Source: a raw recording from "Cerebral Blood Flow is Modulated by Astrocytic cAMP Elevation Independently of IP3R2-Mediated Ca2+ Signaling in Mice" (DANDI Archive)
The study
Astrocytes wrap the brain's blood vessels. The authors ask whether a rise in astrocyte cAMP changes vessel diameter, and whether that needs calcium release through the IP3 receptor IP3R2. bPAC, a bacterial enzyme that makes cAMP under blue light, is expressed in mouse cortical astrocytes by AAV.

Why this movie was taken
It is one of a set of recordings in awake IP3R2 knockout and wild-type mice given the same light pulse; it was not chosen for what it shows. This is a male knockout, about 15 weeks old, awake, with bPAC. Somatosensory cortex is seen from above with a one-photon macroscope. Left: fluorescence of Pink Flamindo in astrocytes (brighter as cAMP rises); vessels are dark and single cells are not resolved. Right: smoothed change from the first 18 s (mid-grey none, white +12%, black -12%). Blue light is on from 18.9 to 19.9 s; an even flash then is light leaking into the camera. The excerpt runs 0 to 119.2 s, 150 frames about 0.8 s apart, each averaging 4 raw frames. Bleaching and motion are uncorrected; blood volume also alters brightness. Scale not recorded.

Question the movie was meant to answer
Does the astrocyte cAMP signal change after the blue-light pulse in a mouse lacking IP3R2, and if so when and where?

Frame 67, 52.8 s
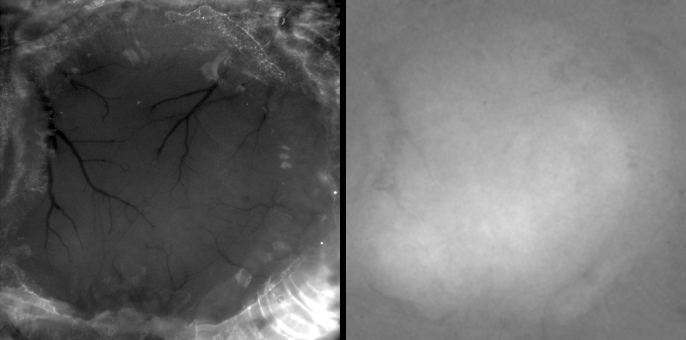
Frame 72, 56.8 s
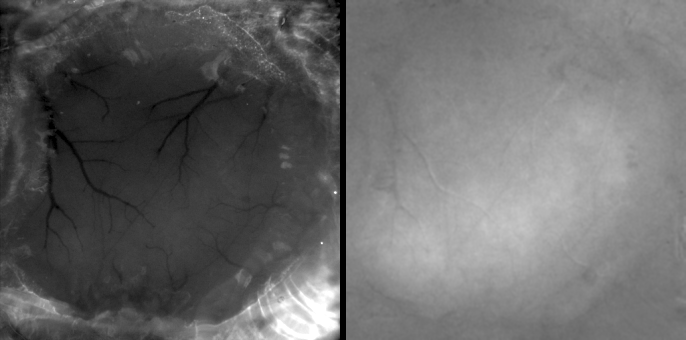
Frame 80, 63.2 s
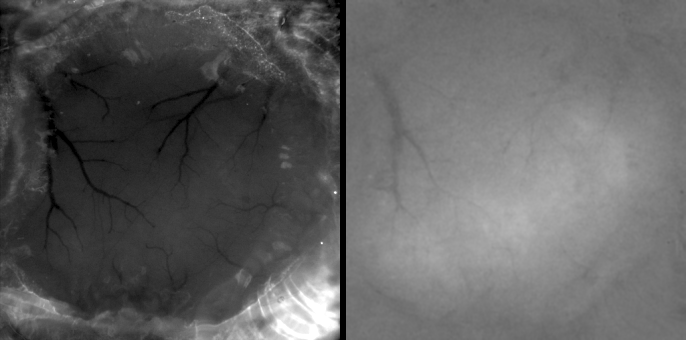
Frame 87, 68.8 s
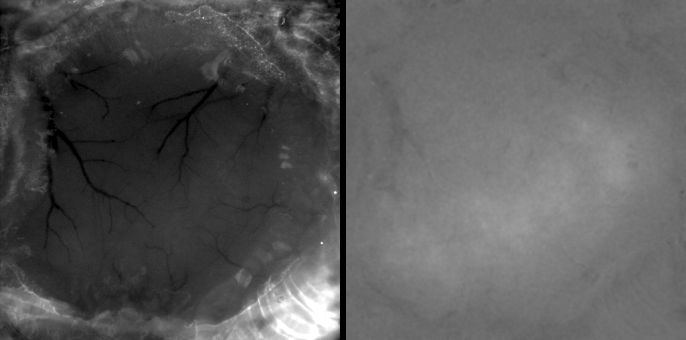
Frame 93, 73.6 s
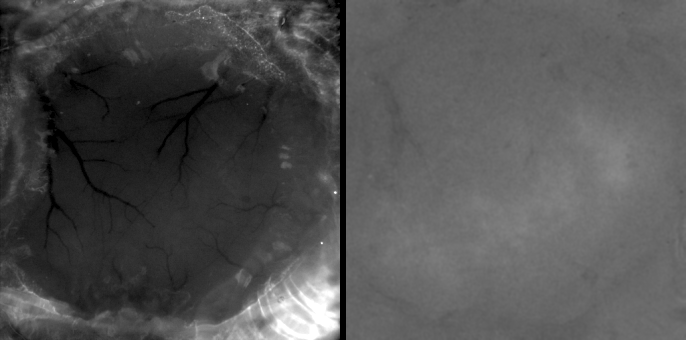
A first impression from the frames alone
Strength and duration of the astrocyte cAMP signal come apart: a lateral patch outlasts the strongest region. Seen: Pink Flamindo is strongest in the lower cortex at 20.0 s, but from about 64 s the lateral patch stands out most, and it is still faintly distinct at 91.2 s and barely so at 106.4 s. It survives several whole-field brightness steps. A sensor near its limit should keep the strongest region high longest, so saturation alone does not explain a weaker patch lasting longer. Inference: these astrocytes may have less phosphodiesterase activity, longer synthesis, or a different bPAC-to-sensor ratio. The earlier notes also report a late-bright band reaching this patch in a second recording of the same mouse. The nearby fixed marks leave a local optical effect possible.

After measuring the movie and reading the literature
A dimmer cAMP patch outlasts the brightest region
After one second of blue light, a side patch of a mouse's cortex showed a weaker astrocyte cAMP signal than the lower cortex but kept it longer, in both recordings of this animal and in one of four recordings from other animals; the cause is not settled.

What is missing comes first. There is no bPAC-free movie, graded light dose, expression histology or phosphodiesterase inhibitor here, so no cause can be shown. The simplest explanation, one decay rate and one starting cAMP level per region, was tested and is rejected.

What is seen: after the pulse the signal holds a sloping shoulder, then falls. Lower cortex rises 11.5%, the lateral patch 7.5%. The order reverses near 72 s, and the patch stays 0.5-0.7 points above until about 102 s, with pre-pulse SD 0.15. At 64 s it is conspicuous but still weaker. The tail is two to three times slower than in lower cortex with two references.

Could the processing have made this? The unsmoothed left panel gives the same values as the smoothed one. Averaging four raw frames to 0.8 s is much shorter than the effect. The excerpt's end matters little: zeroing on the start or the end gives the same reversal. Shift is at most 0.1 px. Uncorrected bleaching is not specific to the patch as far as I can test. Viewing from above merges depths and cells, and that merging could itself create the slow tail.

Does it repeat? Clearly in 3 of 6 recordings, from 2 mice, both knockout: both recordings of this mouse and rec_16130312. One wild type is weak, one shows none, and one knockout is explained by drift. With no clear wild-type case in two, nothing can be said about IP3R2.

Why? In all 3 clear recordings the fitted patch rate is 0.54-0.67 of the lower-cortex rate, outside the shared-rate simulations, and the fit recovers a simulated halved rate. Yet one shared rate with a spread of starting cAMP fits as well or slightly better. The two readings predict opposite things: without a mixture, the patch starts with less cAMP and clears it slowly. I put 60% on a saturating sensor with mixed starting levels and 30% on slower clearance or longer synthesis. The reader's argument against saturation assumes equal sensor ceilings everywhere and does not hold. A pure camera-position effect is unlikely: the same coordinates show no reversal in 3 of 4 recordings of other mice, although late sites lie right of the peak in 6 of 6.

The source paper could not be read, only its record. The nearest opened paper, PMC5544736, shows that Pink Flamindo amplitude and duration with bPAC depend on light duration, and that it saturates. What remains new is the spatial reversal in awake cortex, an instance of expected sensor and enzyme behaviour until clearance is measured directly.

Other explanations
1. Slower clearance (less phosphodiesterase activity) or longer synthesis as the main cause: about 30%. For: rate ratio below the simulated shared-rate range in 3 of 3 recordings, and a simulated halved patch rate is recovered by the same fit (median ratio 0.49-0.54), so the method can see it. Against: a shared rate with mixed cells fits as well or better.
2. Uneven light or a rig gradient as a contributor: about 25%. For: late sites lie to the right of the peak site in 6 of 6 recordings; half-time correlates with the flash-leak map, rho 0.29-0.83. Against: this patch's camera coordinates show no reversal in 3 of 4 recordings of other mice (-0.60, -0.04, -0.15 at 70-83 s; +1.06 in rec_16130312). The leak map is not a dose map.
3. Blood volume or movement: about 7%. Against: steps cancel, shift at most 0.1 px, repeat r 0.98. Slow local blood-volume change is not excluded.
4. Optical effect of the marks: about 3%. A fixed multiplicative factor cannot change decay shape.
5. Noise, display or averaging: under 2%.

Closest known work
Nearest, passages opened: PMC5544736, Pink Flamindo with bPAC in HeLa cells; Kd 7.2 uM; amplitude and duration depend on light duration; fluorescence saturates at about 2.5-fold with forskolin plus IBMX. Same sensor and enzyme. Left as new: a spatial map in awake cortex in which a weaker patch outlasts the strongest region.
PMC6981284 (passages opened): Pink Flamindo in mouse cortical astrocytes, noradrenergic stimulation; mean duration 38 s; cells differ in amplitude, not tied to basal probe intensity. Different driver; no amplitude-duration reversal in the passages read.
PMC8522238 (passages opened): bPAC in hippocampal neurons; longer light gives larger and longer currents; decay half-time 10 s. Different cells and readout.
PMC10487464 and PMC12554215 (not opened, abstracts): optogenetic astrocyte calcium and blood flow; a red-light cyclase in astrocytes.

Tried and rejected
Michaelis-Menten fits: unstable, with negative amplitudes or parameters at bounds.
First mixture fit: failed, wrong-sign amplitudes because the shared background and amplitudes trade off; all numbers in a check are discarded. Repeated with amplitudes bounded to 0.5-2 times the measured rise.
The a check shared exponential fit gave negative amplitudes for rec_16130284 and is not used. Its main-movie BIC ignored autocorrelation; a check corrects for it.
Flash leak as blue-dose map: rejected, because subtracting later frames mixes in the cAMP rise.
Half-time maps: quantised by field steps near 57 and 75 s; qualitative only.
Late-map correlations between different mice (0.37-0.83) may come from shared window shape.
My earlier wording that a late patch in a wild type makes this independent of IP3R2 is withdrawn: 0 of 2 wild types show a clear reversal.

